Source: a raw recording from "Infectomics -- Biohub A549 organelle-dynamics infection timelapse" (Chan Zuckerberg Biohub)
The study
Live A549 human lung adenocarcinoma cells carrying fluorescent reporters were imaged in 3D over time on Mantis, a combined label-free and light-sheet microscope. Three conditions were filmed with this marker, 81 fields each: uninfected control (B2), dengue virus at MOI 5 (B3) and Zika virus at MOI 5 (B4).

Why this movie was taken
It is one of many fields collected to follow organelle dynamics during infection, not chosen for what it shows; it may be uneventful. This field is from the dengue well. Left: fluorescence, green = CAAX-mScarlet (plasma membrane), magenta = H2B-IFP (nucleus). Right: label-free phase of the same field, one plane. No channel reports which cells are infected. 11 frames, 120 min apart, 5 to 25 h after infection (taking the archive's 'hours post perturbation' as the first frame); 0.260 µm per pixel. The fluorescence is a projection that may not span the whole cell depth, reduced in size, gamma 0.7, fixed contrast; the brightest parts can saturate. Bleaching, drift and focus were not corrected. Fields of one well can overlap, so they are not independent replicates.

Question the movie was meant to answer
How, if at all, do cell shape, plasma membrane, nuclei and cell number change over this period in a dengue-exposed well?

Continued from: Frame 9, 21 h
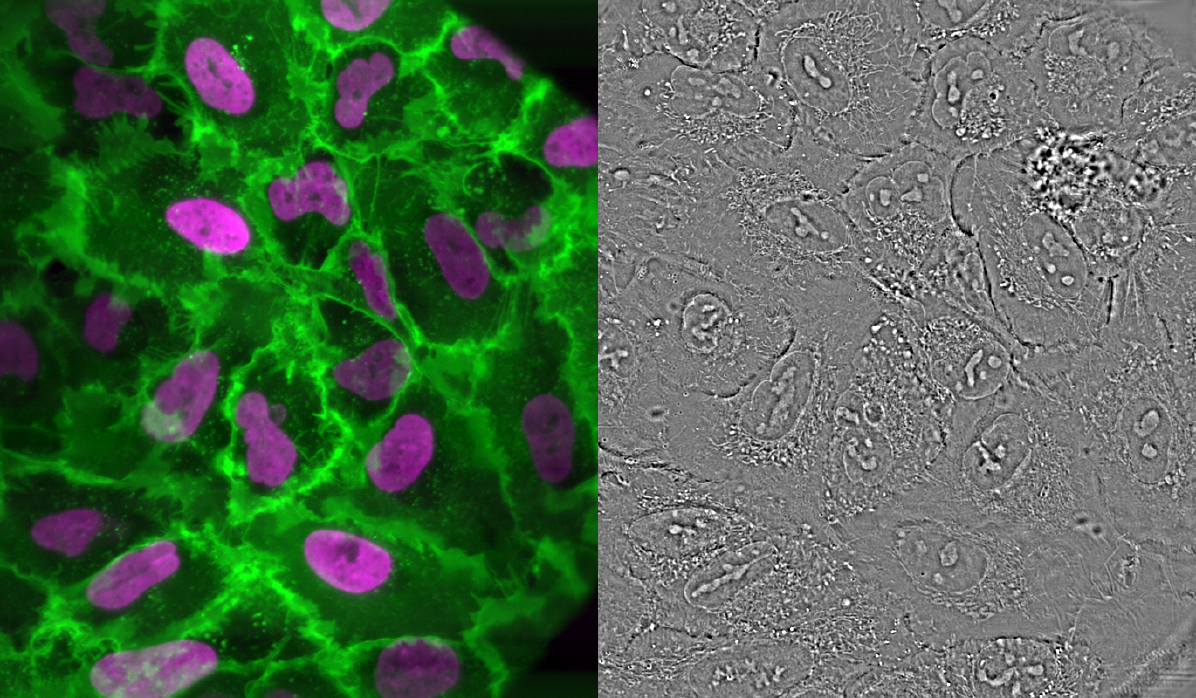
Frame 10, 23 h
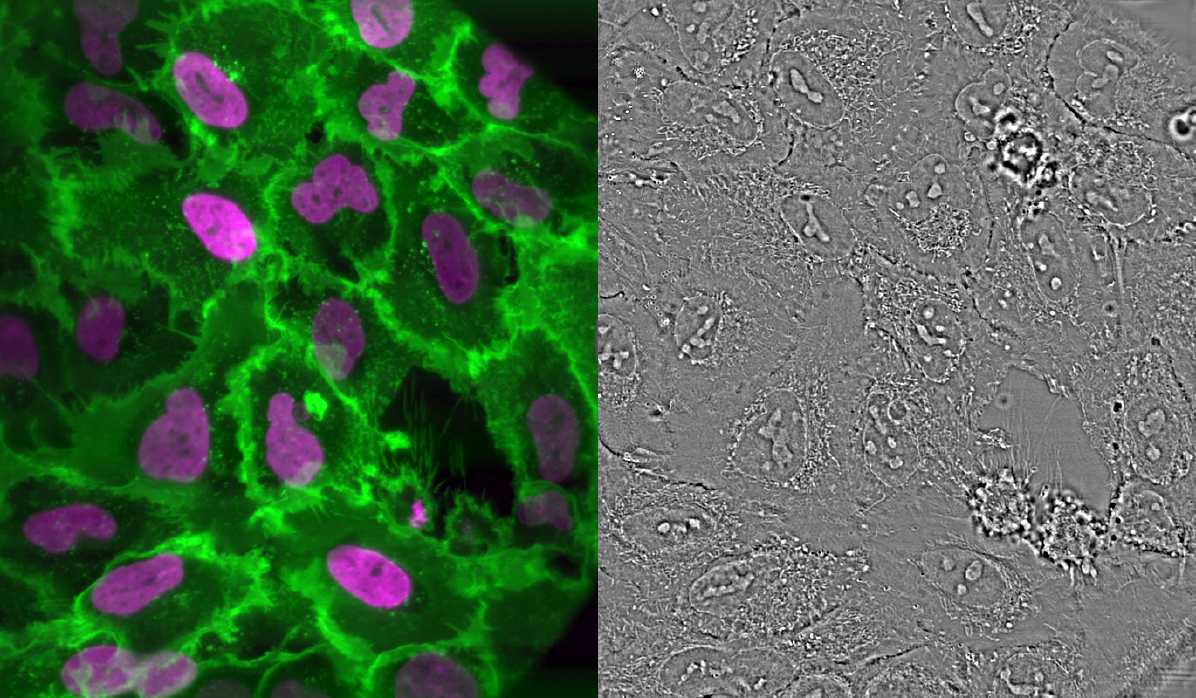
A broad cell low in the right half of the sheet has lost its flat form, reopening the gap. Its oval nucleus is gone, and fine, aligned CAAX-positive fibres cross the bare space, probably retraction fibres left on the substrate. At the gap's lower edge lie two rounded, granular, bleb-rich bodies. Each holds a ragged bar of H2B, one small and intense, the other faint, and the bars lie roughly parallel about 13 µm apart.

One chromatin bar in each of two paired bodies fits late anaphase or cytokinesis, when surface blebbing is also common, and the faint bar probably lies at the edge of the projected depth. The rough texture and unequal H2B, unlike the smooth pair at 19 h, leave apoptosis of one or two cells possible. The slim, wedged nucleus seen above at 21 h is no longer recognisable, so loss of that cell is also plausible. Re-spreading would favour division; infection cannot be inferred either way.

The crescent nucleus at the right has rounded into an oval as the granular material shifted away, so its indentation was reversible and probably mechanical. The presumed daughter's nucleus remains lobed. In the micronucleated cell, a CAAX-rich clump, perhaps membrane debris, now lies beside the micronucleus, and the main nucleus is still indented next to it.

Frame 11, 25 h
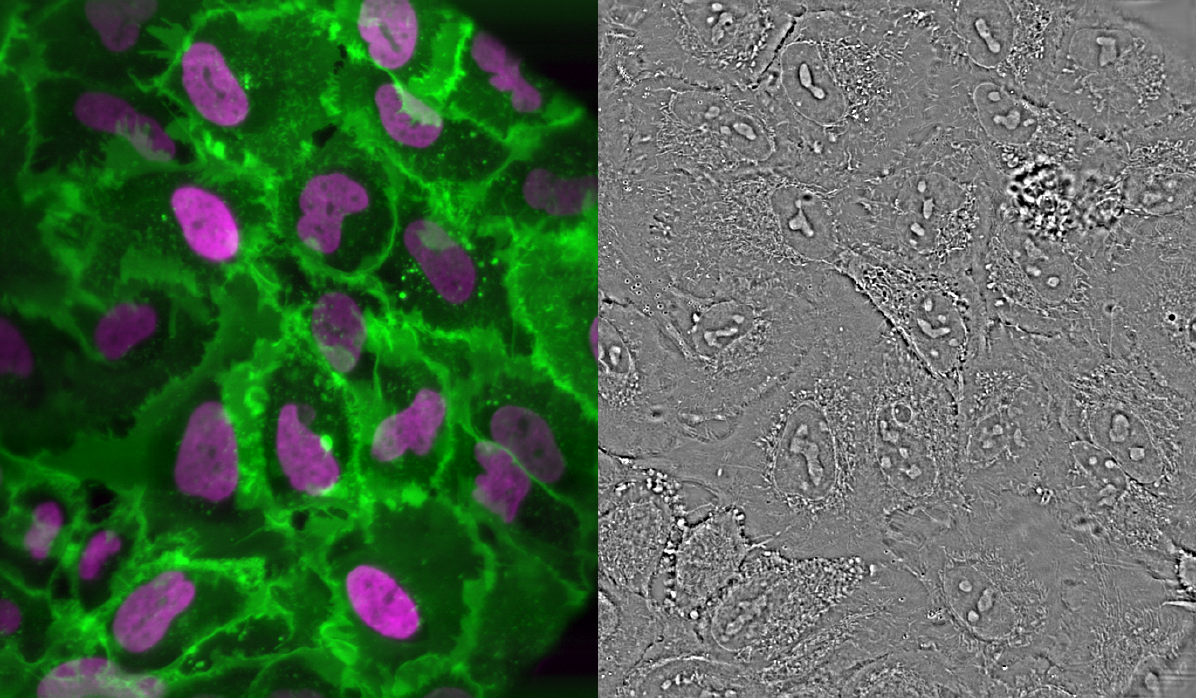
The cell that rounded up at 23 h probably divided rather than died. The rounded bodies and condensed H2B mass are gone, the gap has re-sealed, and a flat cell with a lobed nucleus and nucleoli occupies part of it. A second lobed nucleus to its right, brighter in H2B than its dim neighbours, is probably the sister, but it could also be the compact neighbour seen there at 23 h after re-flattening. Loss of one cell is therefore not excluded.

Another division has probably occurred at the lower left, where a bean-shaped nucleus has been replaced by two small, compact nuclei in adjacent contracted cells. Together they hold about as much H2B as the nucleus they replaced, which fits sisters in early G1 before re-spreading.

The earlier presumed daughter's nucleus is still lobed ten hours after its probable division, whereas its likely sister's has smoothed into an oval, so the two have recovered differently. The micronucleus is still present in its own cell, whose main nucleus remains notched beside it. The granular body at the upper right persists, probably as debris.

By 25 h the sheet is continuous, motile and still dividing, without widespread rounding or chromatin collapse. Dengue's effect, if any, cannot be judged without infection labelling and a matched comparison with uninfected wells.

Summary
A549 cells migrate by protruding an actin-driven front and retracting their rear. When free edges meet, they form contacts, and cells also round up to divide and then re-spread. CAAX-mScarlet follows these surface changes and H2B-IFP the accompanying nuclear ones. At 5 h, fringed lamellae bordered an open gap crossed by a stretched, ruffled cell. That cell shed its long rear process, turned toward free space and, by 13 h, joined the opposite sheet. By 15 h it had probably divided, as two compact cells with indented nuclei were joined by a strand. A similar bridged pair, with halved H2B in the nucleus that could be measured, had appeared at 7 h. The gap had sealed by 17 h. Two divisions are best supported because rounded pairs became two flat cells: one at the upper left (17 to 19 h) and one at the left edge (19 to 21 h). Rounded, bleb-rich bodies at 23 h, each with a bar of H2B, were followed by re-spread cells at 25 h, so division is likelier than death but not proven. Another pair of probable daughters appeared at 25 h, together holding about the H2B of the nucleus they replaced. Several bent nuclei recovered their shape, which fits mechanical deformation. No complete mitosis was followed, as frames were two hours apart.

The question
The movie answers this partly. It shows what changed but not whether dengue caused it. Cells went from spread, free-edged and ruffled (5 h) to a continuous sheet (17 to 25 h), broken only by brief rounding at 19 and 23 h. Plasma membrane moved from free ruffles to fringed contacts, without widespread blebbing or obvious cell fusion. Most nuclei stayed smooth or deformed reversibly, and a few were lobed. Visible nuclei rose from about 15 at 5 h to about 25 at 25 h, through division and probably immigration, so this is not a proliferation rate. Loss of single cells cannot be excluded. Three uninfected B2 fields also show division and lobed nuclei; in some, free edges advance or refractile bodies lie over living cells, so none of these features is specific to dengue. Infection labelling and counts across many fields are needed to judge it.

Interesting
1. One cell carried a small, weakly H2B-positive body beside its nucleus in every frame from 5 to 25 h, about 3 µm wide at first and 4 to 5 µm later, with a sharp outline in phase. It is most likely a micronucleus; in HeLa cells these are stably kept for up to a cell cycle (PMC2851613). The main nucleus became indented beside it without dividing. Confidence is high for persistence and moderate for identity. DNA, lamin and cGAS staining would test it.

2. The presumed daughter's nucleus stayed lobed from 15 to 25 h, while its likely sister's smoothed by 25 h and the left cluster's lobed nucleus relaxed between 13 and 19 h. Lobing can therefore resolve, and missegregation or faulty envelope reassembly may explain where it does not. Confidence is low to moderate. Imaging every few minutes with a lamin reporter, in infected and control wells, would help.

3. Dark, granular material lay over living cells from 13 h and was larger at 21 h, when a nearby nucleus was missing; a crescent nucleus beside it rounded up by 23 h. It may be dead-cell debris pressing on cells or being engulfed. Confidence is low. Full-depth membrane imaging with a lysosomal pH dye would distinguish these.

